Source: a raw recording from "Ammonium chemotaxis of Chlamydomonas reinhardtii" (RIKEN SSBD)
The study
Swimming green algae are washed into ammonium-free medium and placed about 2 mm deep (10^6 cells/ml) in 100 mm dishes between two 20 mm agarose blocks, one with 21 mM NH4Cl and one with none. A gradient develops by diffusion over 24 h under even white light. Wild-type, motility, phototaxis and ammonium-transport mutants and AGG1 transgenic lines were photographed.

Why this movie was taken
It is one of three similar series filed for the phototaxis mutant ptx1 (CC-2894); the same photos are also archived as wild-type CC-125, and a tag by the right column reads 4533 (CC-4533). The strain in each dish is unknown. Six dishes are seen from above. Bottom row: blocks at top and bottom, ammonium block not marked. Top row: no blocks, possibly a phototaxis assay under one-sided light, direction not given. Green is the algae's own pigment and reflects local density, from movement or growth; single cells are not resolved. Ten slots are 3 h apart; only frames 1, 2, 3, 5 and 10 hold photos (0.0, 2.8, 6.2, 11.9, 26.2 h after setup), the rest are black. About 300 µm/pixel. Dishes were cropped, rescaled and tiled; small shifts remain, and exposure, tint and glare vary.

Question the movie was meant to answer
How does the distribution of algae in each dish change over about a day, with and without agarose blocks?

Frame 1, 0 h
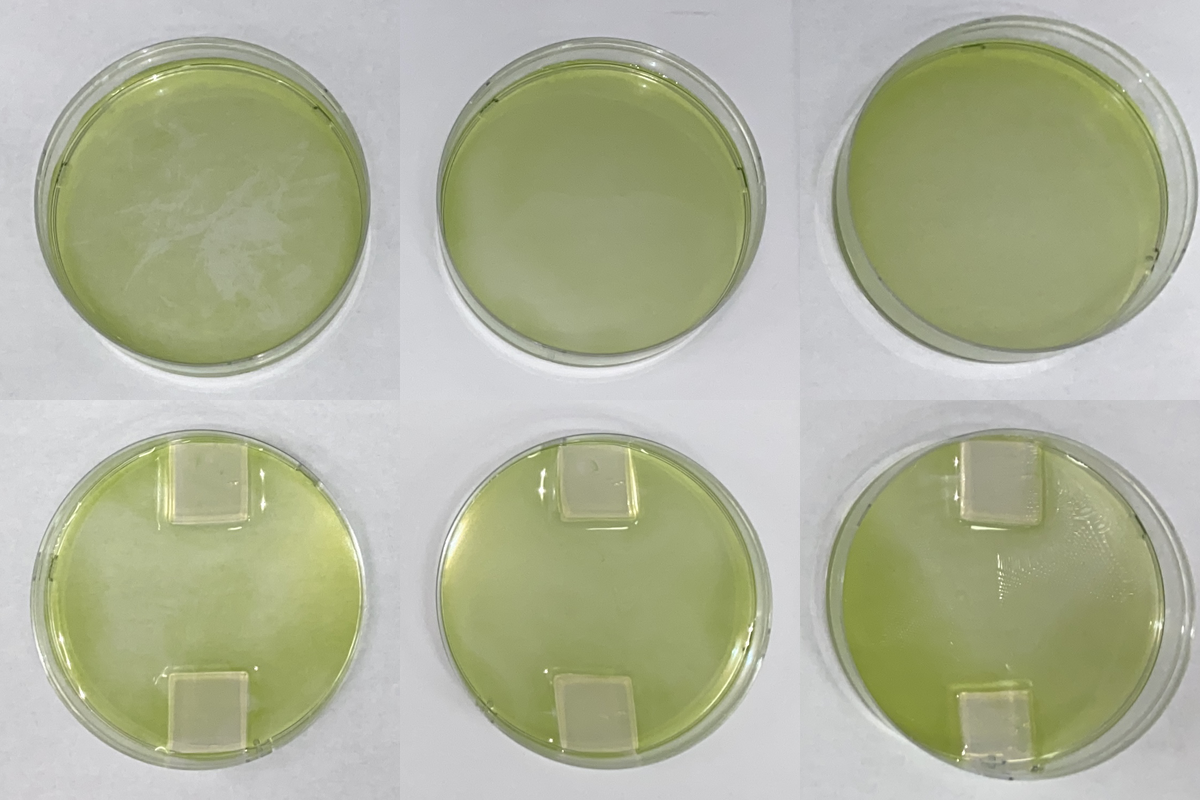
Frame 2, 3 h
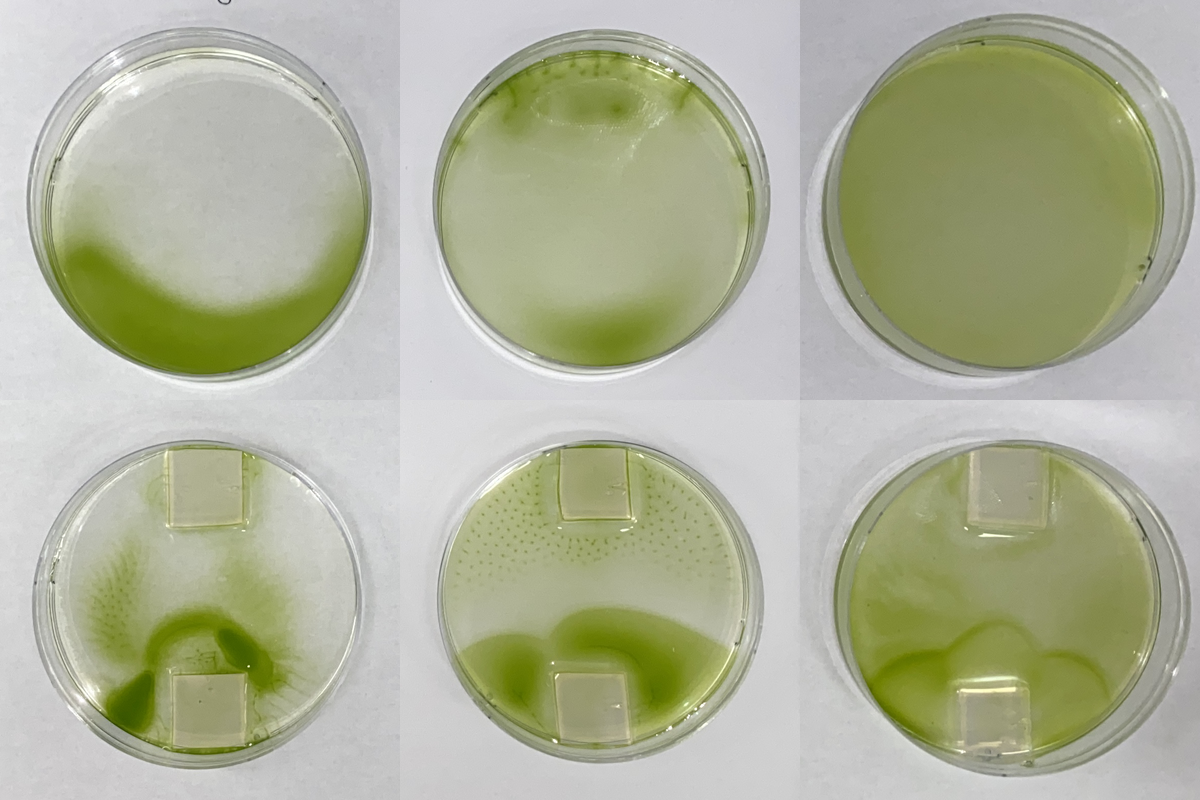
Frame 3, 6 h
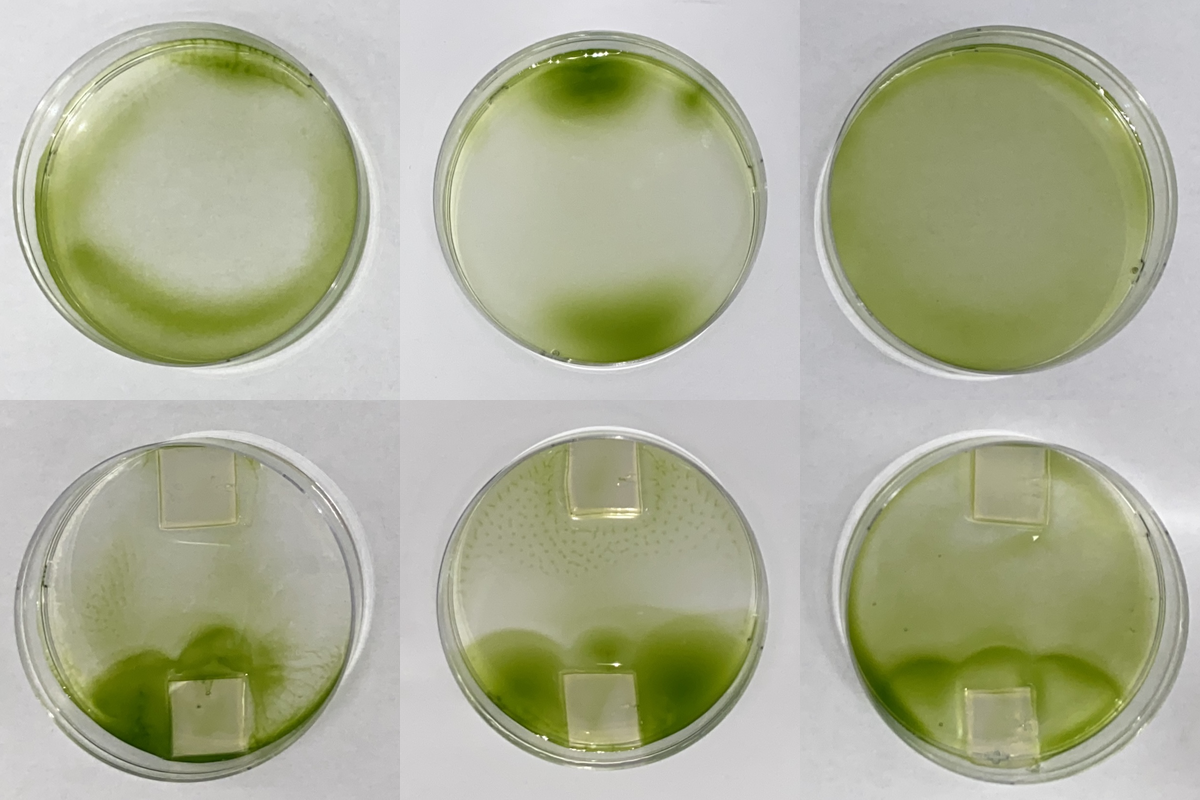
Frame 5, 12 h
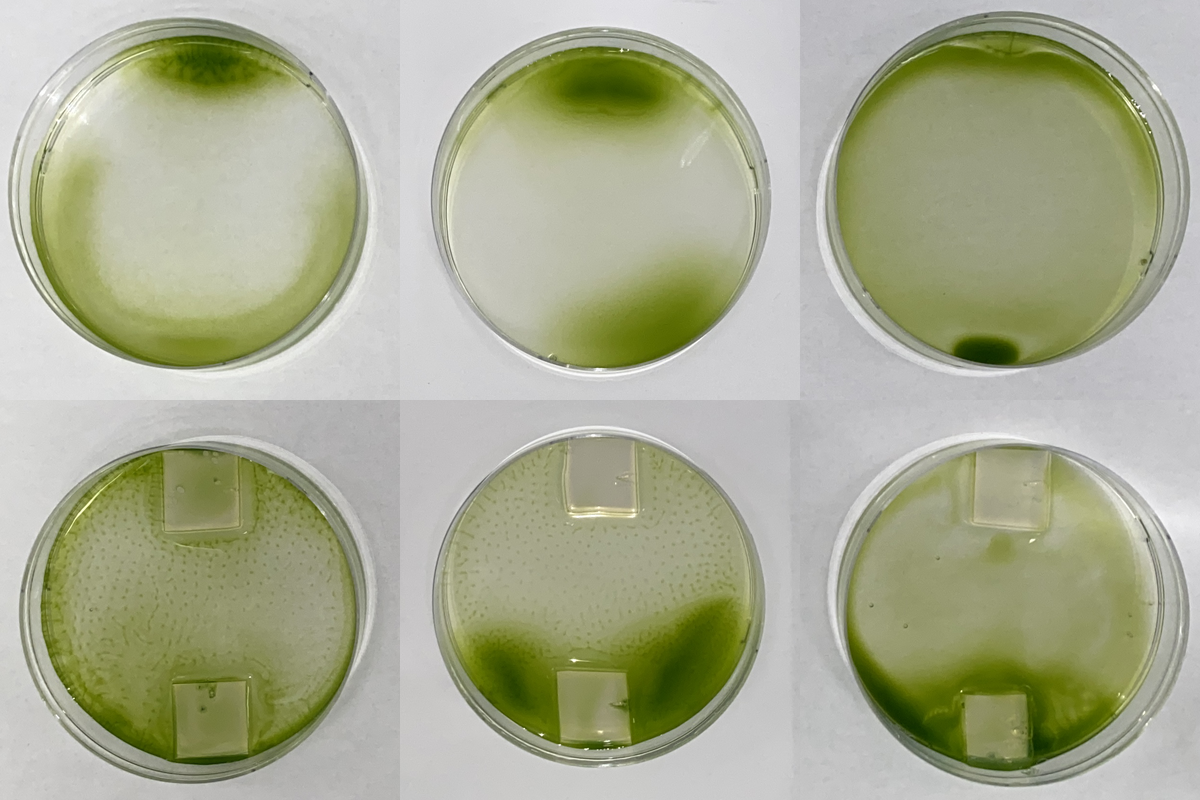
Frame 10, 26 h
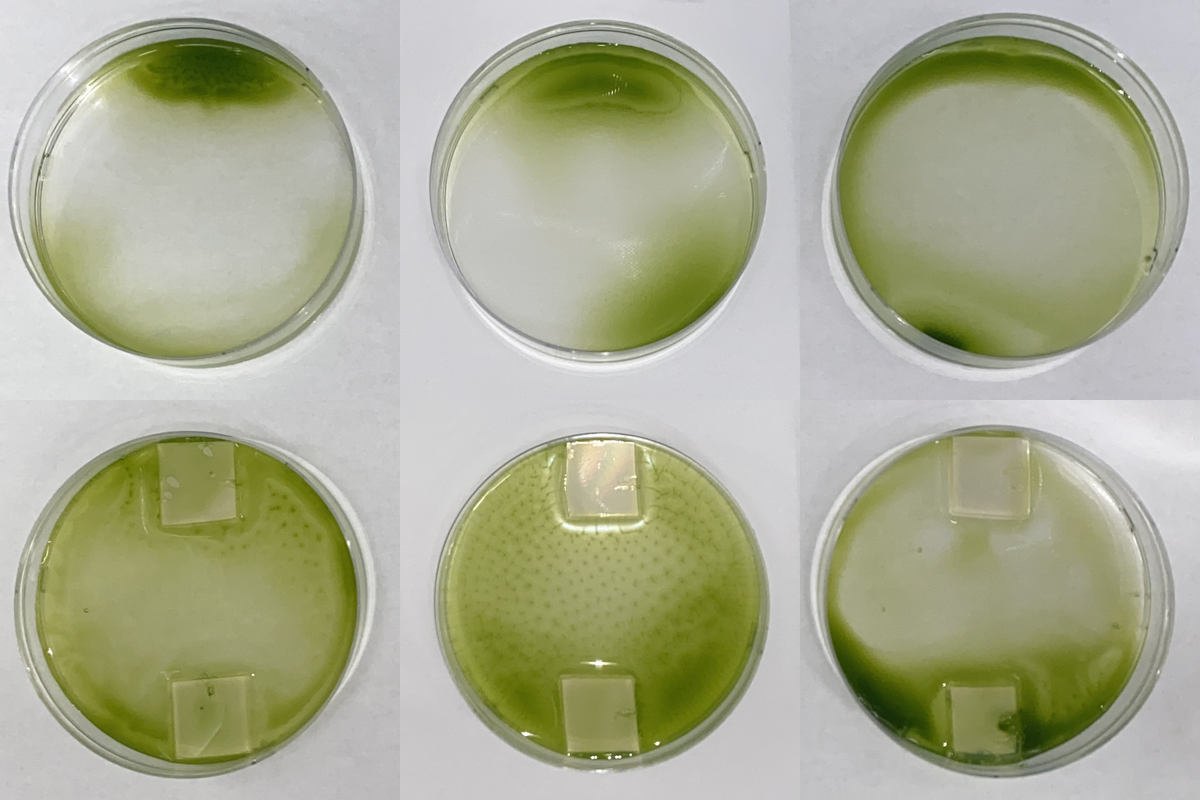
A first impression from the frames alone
A thin scalloped crest of cells contracts toward the block instead of spreading outward. Frames: at 3 h the front is a set of joined arcs with cusps, denser at its rim than just behind it. By 6 h it is denser and nearer the block, and by 12 h it is replaced by a gathering close to the block. Inference: a rim denser than the area behind it suggests cells stop at a preferred level or make a local gradient by taking up ammonium, rather than climbing to the source. The cusps may mark where ammonium fields or flows from adjacent block faces meet. Convective flow carrying cells inward is a serious alternative.

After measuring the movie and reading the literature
Three-lobed algal crest stalls short of agarose block
In all three experiments swimming algae form a thin three-lobed crest one to two centimetres from one agarose block, but the crest does not shrink inward as a whole in the first six hours, and its kinked shape does not fit simple diffusion from the block; the cause was not tested.

The claim that the whole crest contracts does not hold between 3 and 6 h: this happened in 0 of 3 runs. The centre lobe moves toward the block in 2 of 3, and one left lobe clearly moves out, from 16 to 21 mm (a check agrees). Nor could the cause be tested: there is no tracer, ammonium map or non-swimming control in these dishes.

What is seen is a thin green crest around the lower block in the right-hand dish, in 3 of 3 runs. It is absent at setup and in the no-block dish, denser than either side, and sharper by 6 h. It has three lobes facing the open sides of the block, and later most algae gather nearer the block or lower wall, incompletely in one run.

The shape is informative. At 12 of 12 corners the crest kinks inward, whereas every level line from my diffusion models, with or without uptake, is a smooth dome. Only 4 of 12 corners dip by more than 1 mm below both neighbouring lobes, so 'scalloped' is fair but shallow in places. Flow out of each face could make lobes; a scaling estimate allows it, and the paper's dye spread 32 times faster than its published diffusion coefficient, which the authors put down to image processing. Neighbouring block dishes also have lobed fronts. All this is inference: the models are two-dimensional, and a rough jet model did not discriminate.

Whether cells swim in or are pushed out is open. Lobe interiors fall below setup in 3 of 18 to 15 of 18 boxes depending on colour measure and reference. The paper's swimming-defective mutants do not gather normally, which favours swimming. Uptake could pull the edge back, but only with values I chose, and amt4 cells still respond.

Could the data handling produce this? The crest, no: it is in single photos, repeats and is absent from controls. Views from above merge surface and bottom cells, so a crest could be a surface layer. Cropping, rescaling and hand-set block edges make moves under 2-3 mm unsafe. Blue clipping hides peak density. Five photos over a day cannot show how the crest travelled.

The nearest paper, PMC10319813, already reports the densest region forming mid-dish and moving to the ammonium block, and calls it collective migration. What remains is the lobed shape, the independent lobes and the doubt they raise about diffusion; its figures were not seen. Dye or beads with live and non-swimming cells, and a round block, would decide.

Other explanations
1. Flow sweeping or carrying cells, little taxis: about 20%, raised after a check. For: normalised interior density is below setup in 9 to 15 of 18 boxes, and other3 has a clear centre. Against: raw blue-red shows only 3 of 18; the paper reports no positive response in paralysed pf14 and a defect in gliding-only pf18, though not in these dishes.
2. Preferred intermediate ammonium, salt or pH level, as in E. coli facing mixed cues: about 15%. For: the band stands off for hours and the centre can be sparse. Against: later gathering near the block, which dilution could also explain. It needs flow or another cause for the kinks.
3. Uptake with diffusion only: about 8%. For: retreat can be modelled. Against: no kinks in the models; the other2 left lobe moves out.
4. Cell-cell cohesion as the paper proposes: about 7% as the main cause of the lobes. Aggregates are reported but do not predict lobes per face.
5. Bioconvection or a surface-depth effect near the block: about 8%; not testable from above.
6. Imaging or tiling artefact: about 2% for the crest; up to several mm of its position is uncertain.

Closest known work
PMC10319813 (opened; nearest): same assay and probably the same data; same inward move of the densest region along a centre strip. Left as new: three lobes tied to block faces, lobes moving independently, and a shape diffusion does not give; these may be visible in its unviewed figures.
PMC8943191 (opened at keywords): E. coli band at a distance from a source of nutrient plus low pH, moving outward as t^1/2. Same: sharp stand-off band. Differs: organism, 1-D channel, no lobes.
PMC4794234 (opened at keywords): Dictyostelium breaking down attractant form a dense leading wave. Same: dense front. Differs: cells leave a well, no lobes.
PMC11621555 (opened at keywords): later ammonium chemotaxis work from the same group; the passages seen describe no lobed front.
PMC8536744 (not opened, abstract): E. coli travelling bands in a channel.
Ten open-access searches found no match; this does not show absence from print.

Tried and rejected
Fixed-column profiles overstated main side-lobe retreat (left 9.3 to 3.9 mm); traces gave 9.4 to 8.1 and 10.4 to 7.3. First dip score rejected: plain domes scored 0-3 mm; replaced by a kink measure with a drawn control. My earlier statement that lobe interiors were not depleted is withdrawn. My earlier statement that the crest always dips at the corners is narrowed to an inward kink, 12 of 12, with a dip over 1 mm in 4 of 12. Toy jets are not a fluid model and are not used as support. Ridge strength as a mark of one strain rejected: left and centre block dishes score similarly. Searches for convection in agarose-block assays found nothing relevant.

